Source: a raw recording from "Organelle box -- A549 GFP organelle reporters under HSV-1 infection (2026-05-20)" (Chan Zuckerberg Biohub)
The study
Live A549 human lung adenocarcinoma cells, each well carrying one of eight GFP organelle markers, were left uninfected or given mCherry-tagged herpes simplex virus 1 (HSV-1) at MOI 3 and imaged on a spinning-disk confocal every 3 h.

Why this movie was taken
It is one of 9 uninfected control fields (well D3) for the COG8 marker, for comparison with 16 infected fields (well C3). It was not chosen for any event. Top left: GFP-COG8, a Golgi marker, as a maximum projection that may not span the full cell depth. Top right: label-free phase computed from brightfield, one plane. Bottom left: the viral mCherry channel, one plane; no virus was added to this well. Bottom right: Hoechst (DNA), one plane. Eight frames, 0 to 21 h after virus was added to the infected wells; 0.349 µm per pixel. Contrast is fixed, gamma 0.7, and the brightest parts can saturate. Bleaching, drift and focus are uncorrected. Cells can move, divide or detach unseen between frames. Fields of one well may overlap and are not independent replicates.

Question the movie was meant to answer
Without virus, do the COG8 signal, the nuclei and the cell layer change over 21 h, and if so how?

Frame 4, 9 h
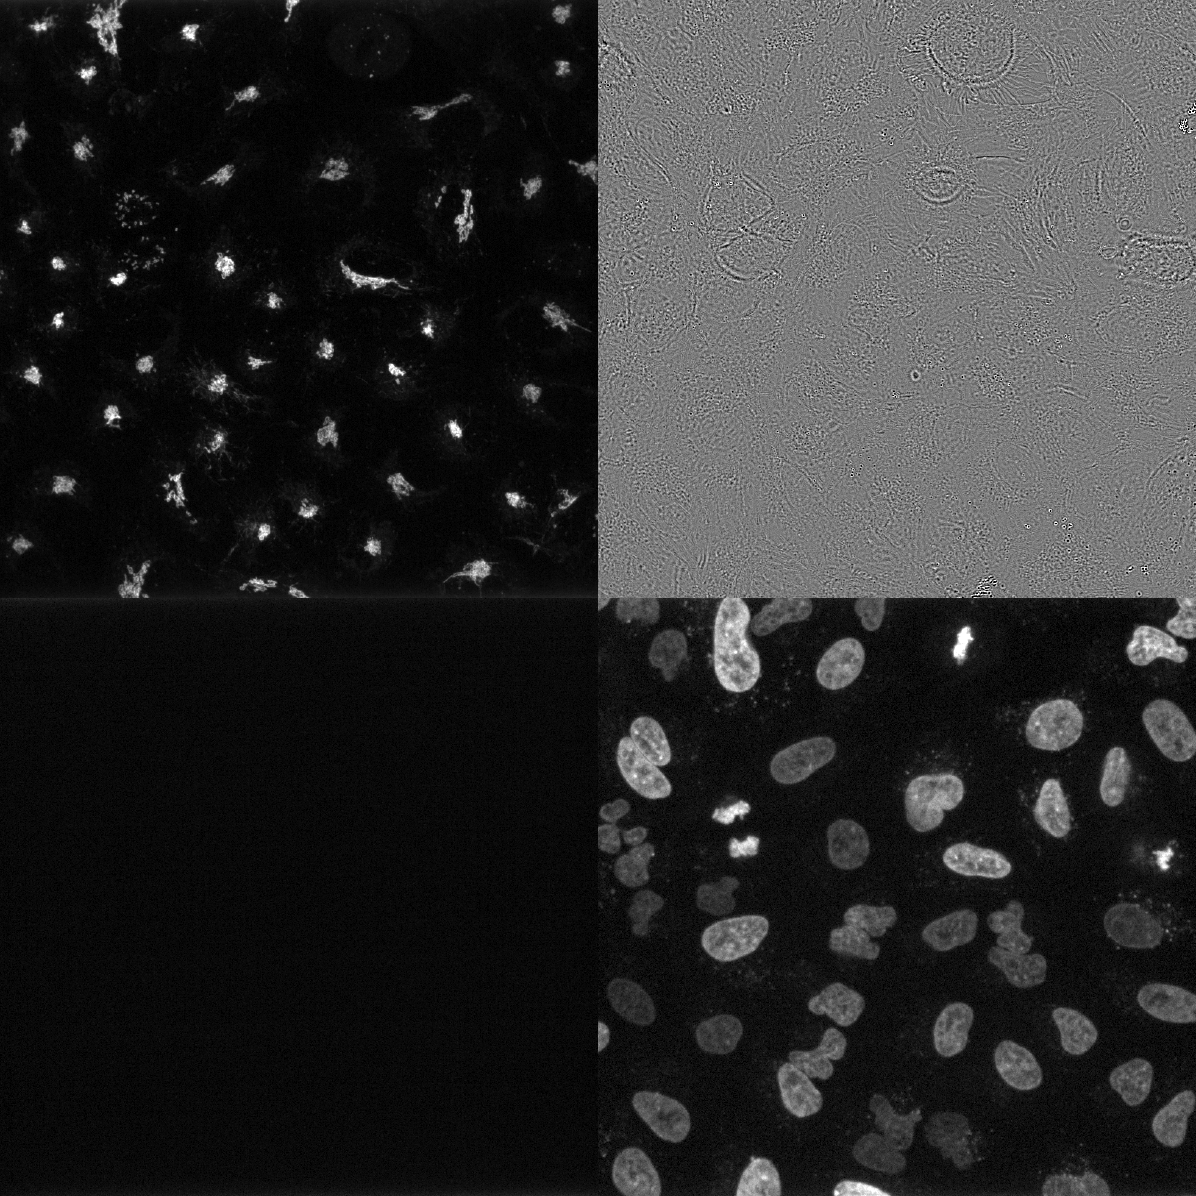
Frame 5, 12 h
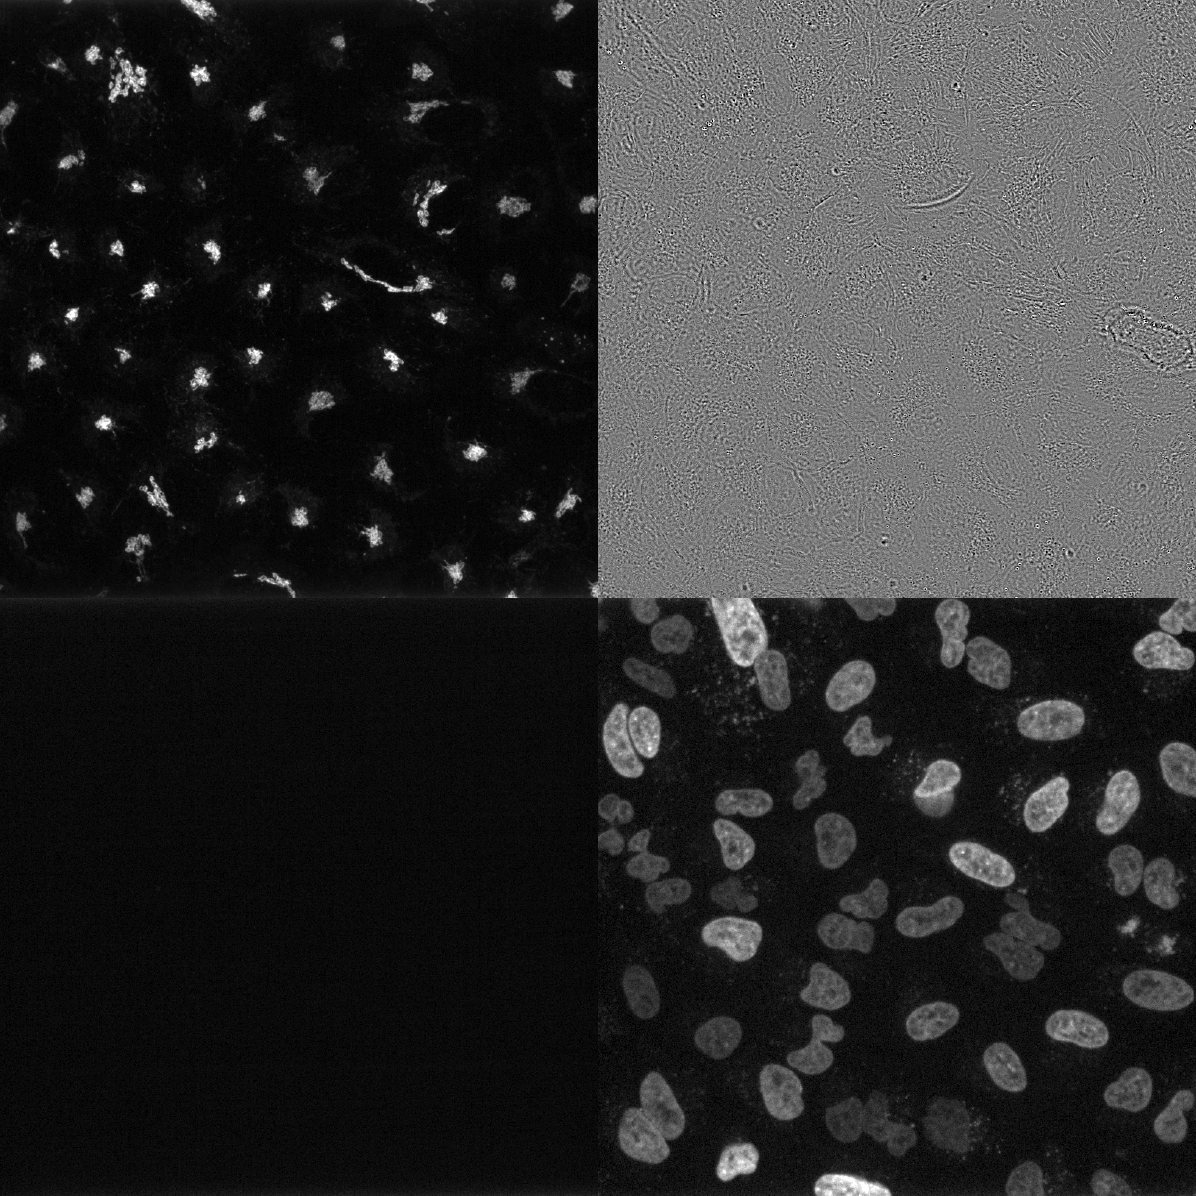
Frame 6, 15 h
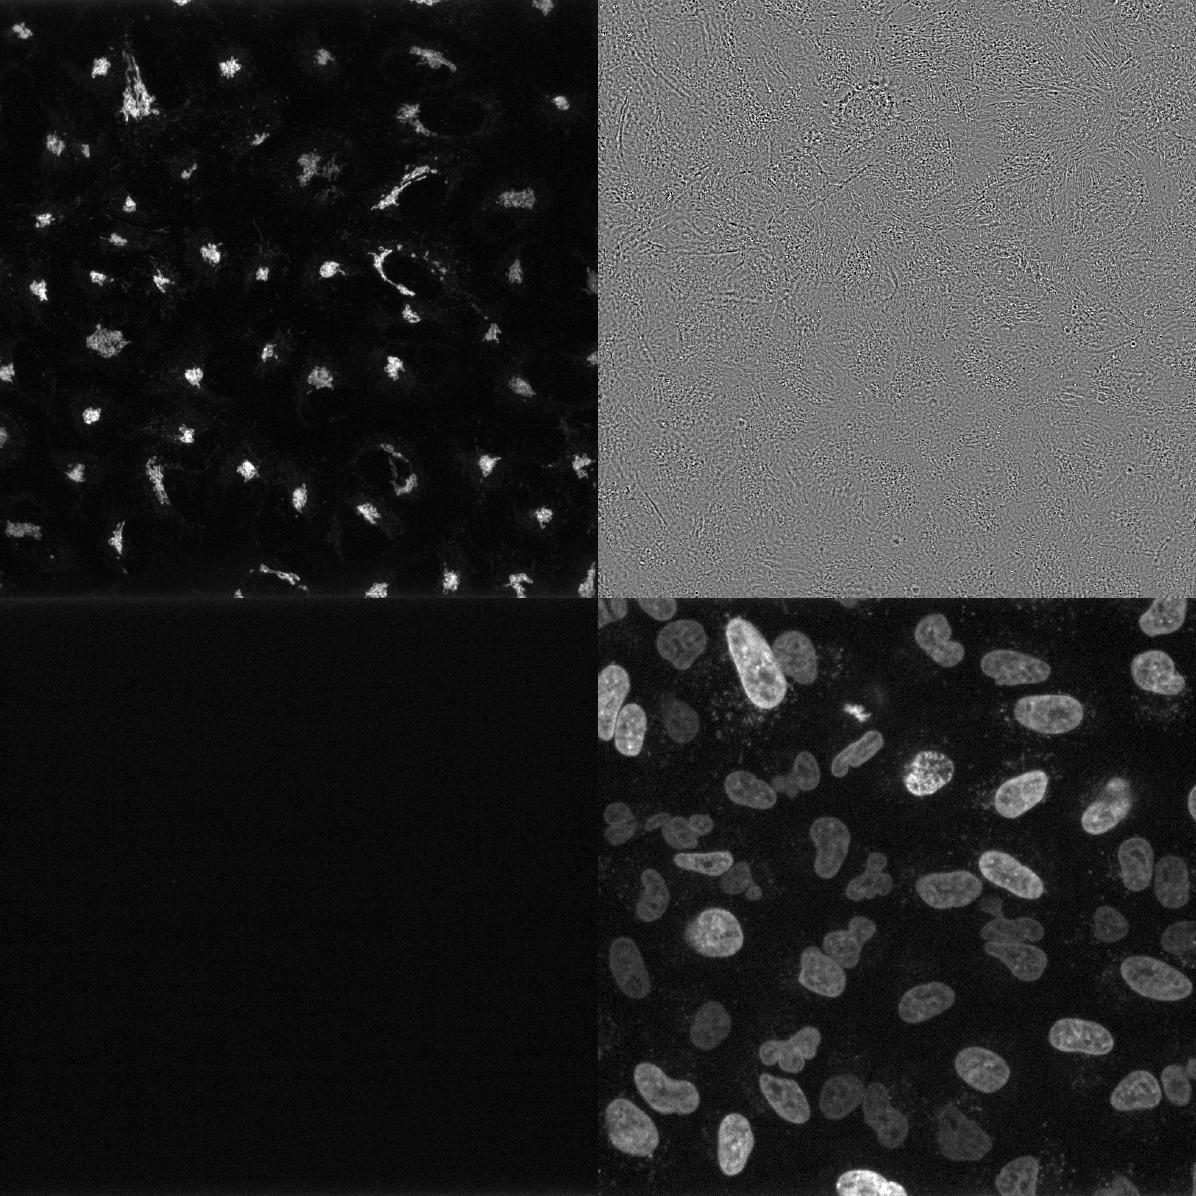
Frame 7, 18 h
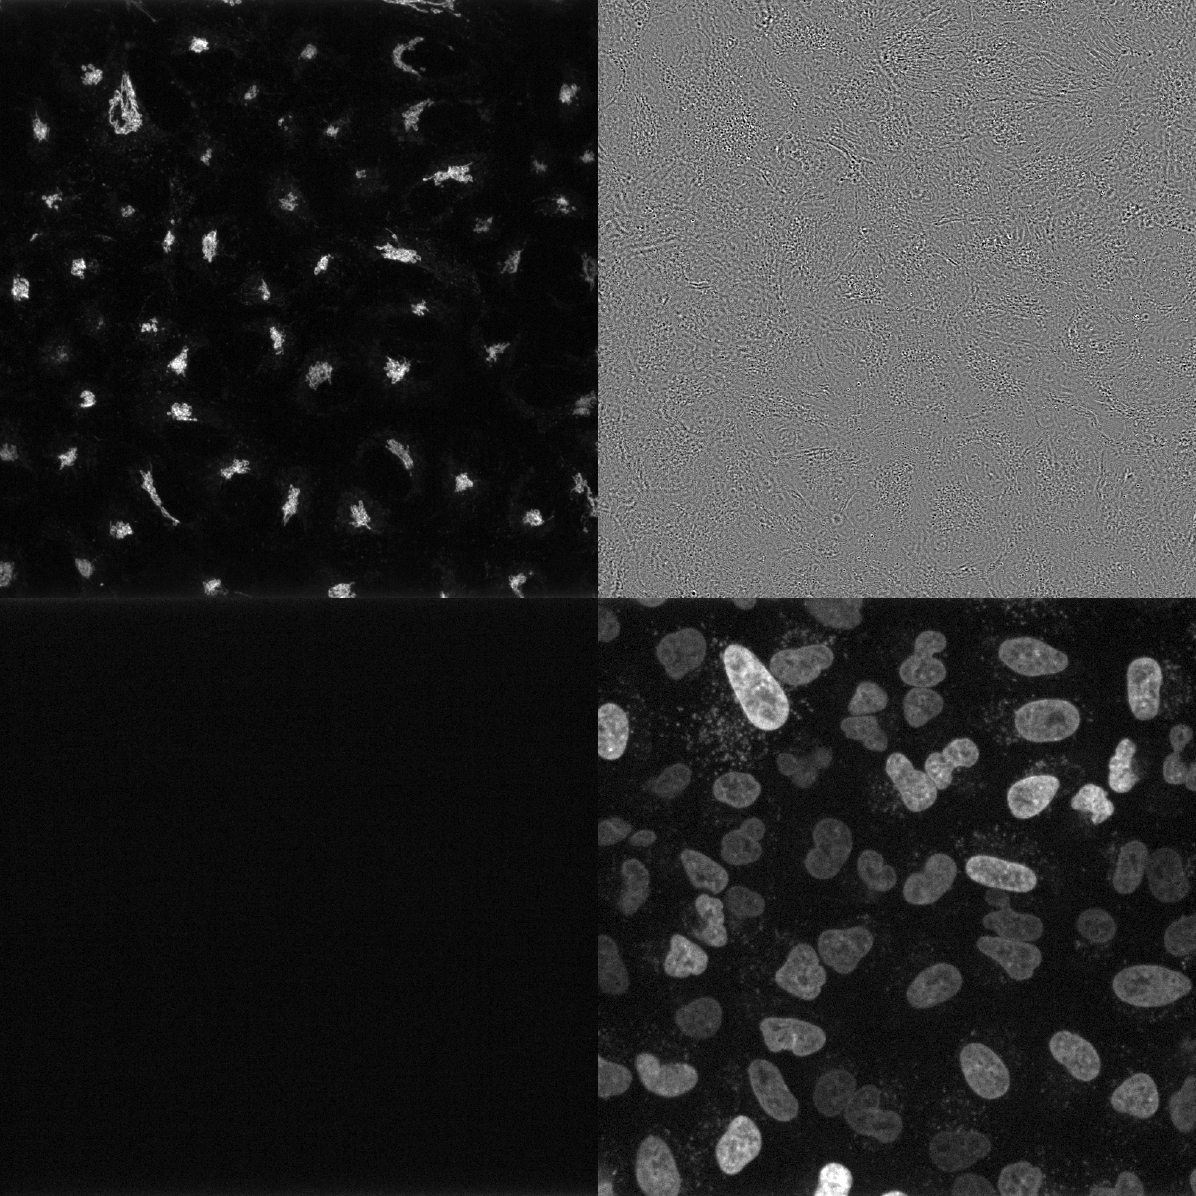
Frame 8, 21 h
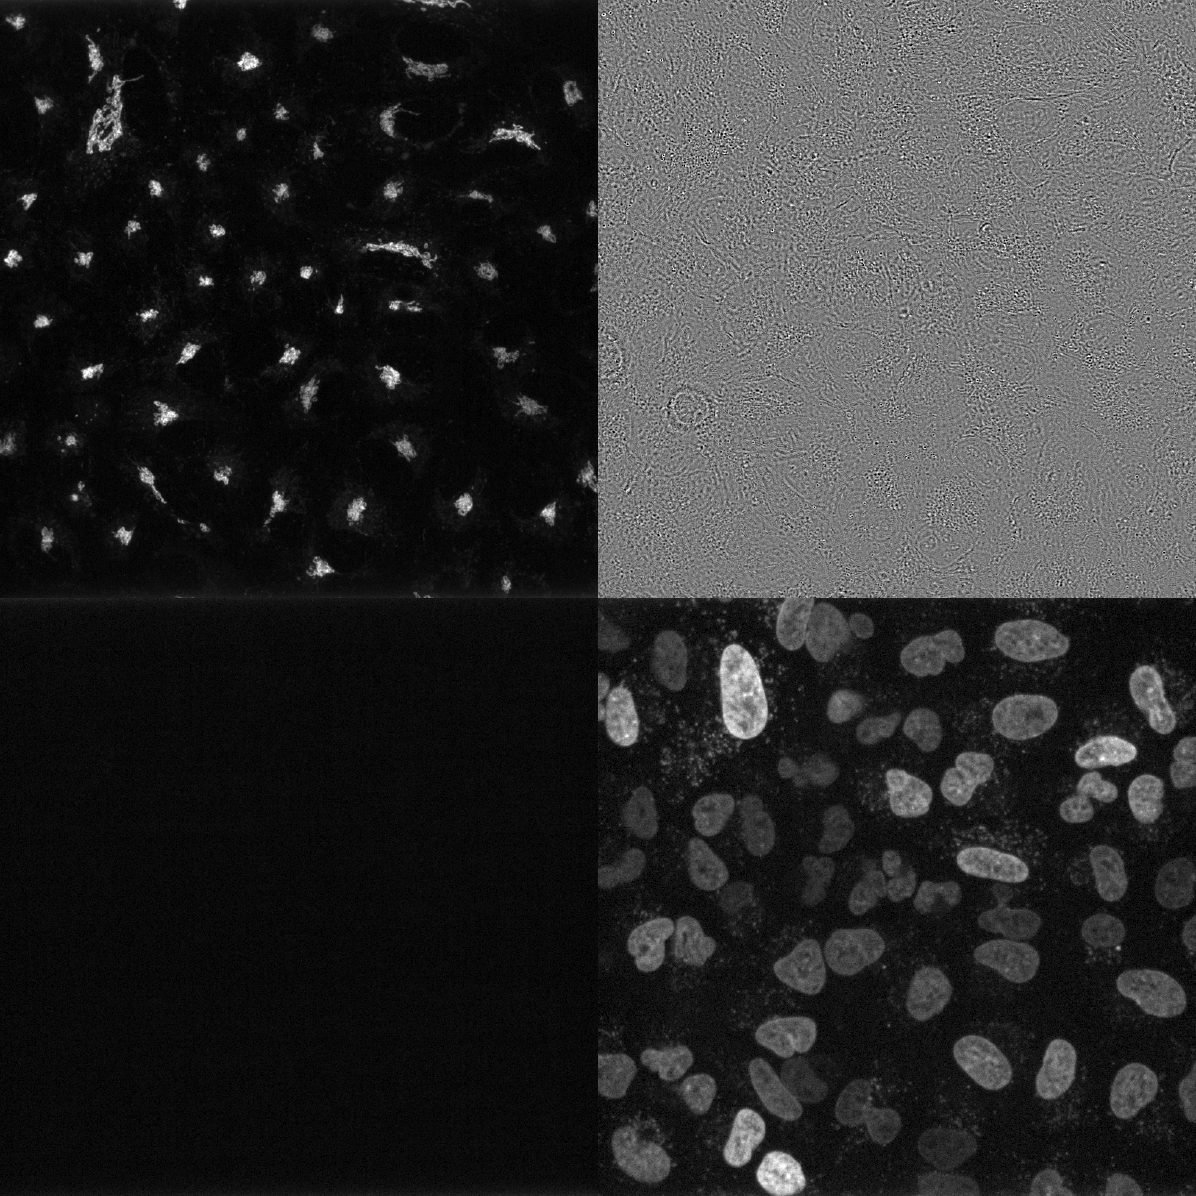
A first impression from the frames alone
Post-mitotic nuclei stay lobed for 6-12 h without virus. Frames: many pairs formed from about 9 h onward are broken into lobes. Some, such as the stacked pair right of centre, become nearly smooth only by 18-21 h, while others never do. One keeps a bud joined by a Hoechst-positive neck from 12 to 21 h. Established knowledge: daughter nuclei usually round up within about an hour or two as the envelope seals and the nucleus imports protein and expands. Inference: expansion is unusually slow, or mild missegregation, lamina weakness, or Hoechst and light stress is acting. One two-lobed nucleus at 0 h, and lobed nuclei at 0 h in another field of this well, show that light received during the movie is not the only cause. This matters for the study because nuclear deformation could be wrongly credited to HSV-1.

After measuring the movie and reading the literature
Uninfected A549 daughter nuclei can stay lobed
In three imaged regions of one uninfected well, 26 of 148 nuclei at 21 h were clearly lobed, and some nuclei that came out of division lobed stayed so for 9 h or more, so a lobed nucleus on its own does not show viral damage; why they are lobed was not tested.

What could not be tested comes first. There is no dye-free, unlit or three-dimensional nuclear data, so the cause of lobing and the light or Hoechst hypothesis are open.

The observation itself holds. In uninfected A549 cells many sister-like nuclei are lobed from about 9 h. The pair right of centre is multi-lobed at 9 h; its lower member is nearly smooth by 15-21 h, while the upper one keeps a bud on a Hoechst-positive neck through 21 h. A second pair is lobed until 15 h; a third smooths within 3-6 h. Daughters of the two divisions caught at 0 h were nearly smooth at 3 h. Long lobing is real for some pairs, not general.

Lobing is linked to new nuclei. Only 6 of 152 smooth tracked nuclei were scored lobed in the next frame; newly appearing objects were lobed in 91/212 and long-tracked nuclei in 22/190. Broken tracks and merged outlines inflate the contrast. My curated, unblinded counts of single lobed nuclei were 4/171 at 3 and 6 h, 12/113 at 12 h and 26/148 at 21 h.

The rise with time is not uniform. D_3_2 went from 0/56 to 7/43 and D_3_0 from 1/60 to 15/58, but the main movie stayed flat, 3/55 to 4/47. Automatic lobing was also higher at 0 h than at 3 h in all three regions, and lobed nuclei are visible at 0 h in both wells. Hoechst content and crowding did not separate lobed from smooth new nuclei. I therefore favour, as inference, a variable A549 baseline of imperfect nuclear reformation, with dye and light as a serious rival. All uninfected regions come from one well, and D_3_2 and D_3_4 share cells.

Published work makes this a case of a known kind. Nuclei misshapen at birth rise when mitosis is disturbed, while untreated ones are mostly regular by 1.5 h (PMC12157408). Light and a Hoechst-based dye disturb mitosis (PMC10620154; PMC10509460).

One unplanned result: GFP-COG8 is brighter in the cleft than at equal distance elsewhere in 39 of 42 curated images. GFP is projected and Hoechst is one plane, and the Golgi may simply fill the notch.

The practical point stands. The infected field opened also has lobed, blebbed nuclei at 0 h, before mCherry appears; lobing alone should not be credited to HSV-1. A test would be dye-free nuclear reporters, several light doses and 5-10 min intervals.

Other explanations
1. Hoechst plus repeated excitation disturbs mitosis: about 30%. For: rise in 2 of 3 regions; two divisions at 0 h gave near-smooth daughters; PMC10620154 and PMC10509460 report light-dependent mitotic harm. Against: no rise in the main movie (3/55 to 4/47), high automatic lobing at 0 h, and integrated Hoechst did not differ between lobed and smooth new nuclei (p=0.94, 0.99, 0.16). Dye toxicity before 0 h is not excluded.
2. Crowding, medium depletion or plating and handling: about 15%. For: objects roughly double (main 22 to 50). Against: lobed new nuclei had no more neighbours within 80 px (p=0.92, 0.44, 0.74).
3. Golgi or centrosome holding a notch, as main cause: about 7%. For: Golgi in the cleft in 39/42. Against: it may just fill an available notch; no smooth-nucleus comparison or time order was tested.
4. Single-plane cuts, overlap or segmentation explaining the phenomenon: about 3%. The bud and neck recur in four frames and isolated nuclei are lobed, but this is a large error in automatic counts.

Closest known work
Nearest, opened in passages: PMC12157408 measures nuclear shape 1.5 h after anaphase; 5/89 untreated and 27/82 CTCF-depleted nuclei have circularity <0.85, with the interphase population little changed. Same: misshapen nuclei born at mitosis. Differs: gene depletion, SPY-DNA, another metric, no follow-up over many hours in the passages read. What is left here is only the case: uninfected A549 in a Hoechst assay, some lobes lasting 9 h or more, and the Golgi lying in the cleft in 39/42 images.
PMC10509460 (opened in passages): SiR-DNA, a Hoechst-based dye, gives dose-, time- and light-dependent entanglement and anaphase bridges in four human lines. Differs: far-red dye, not A549; lobing not reported in passages read.
PMC10620154 (opened): strong light prolongs mitosis, more in cells entering mitosis later. Differs: RPE1, frames every 3 min, no match for Hoechst, no lobing in the part read.
PMC11468280 (opened in passages): 57 nM Hoechst 33342 inhibits proliferation; shape not the subject.
PMC6123973 (opened in passages): reports dye-related DNA damage and adds Hoechst only at the end.
PMC10308086 (opened in passages): nuclei are rounded right after mitosis and deform later.
PMC7290758, PMC8834581 (opened): Golgi and centrosome through the cell cycle; no match for the notch words searched.
PMC10035514 (abstract opening only): misaligned chromosomes in breast cancer.

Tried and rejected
Two automatic segmentations showed more low-solidity objects late, but galleries exposed merged pairs and Hoechst puncta; curated counts replaced them. Curation covered 3, 6, 12 and 21 h, not 0 h. Track age is biased by broken outlines and kept as support only. Crowding and Hoechst content did not separate lobed from smooth new nuclei. The first Golgi test used a ring farther from the nucleus than the cleft; it was replaced by a distance-matched one, then limited to curated nuclei to remove false clefts made by puncta. A cumulative-light account was lowered after the flat main movie and the high 0 h values were weighed.
Could the data form produce it? Hoechst is one plane, so a lobe or neck may be part of a fuller three-dimensional shape, but a bud repeated over four frames is unlikely to be focus alone. GFP is a maximum projection over a single-plane nucleus, so Golgi above or below the notch cannot be told from Golgi in it. Gamma and saturation distort the grey-level ratio, less so the 39/42. Three-hour gaps hide division times.

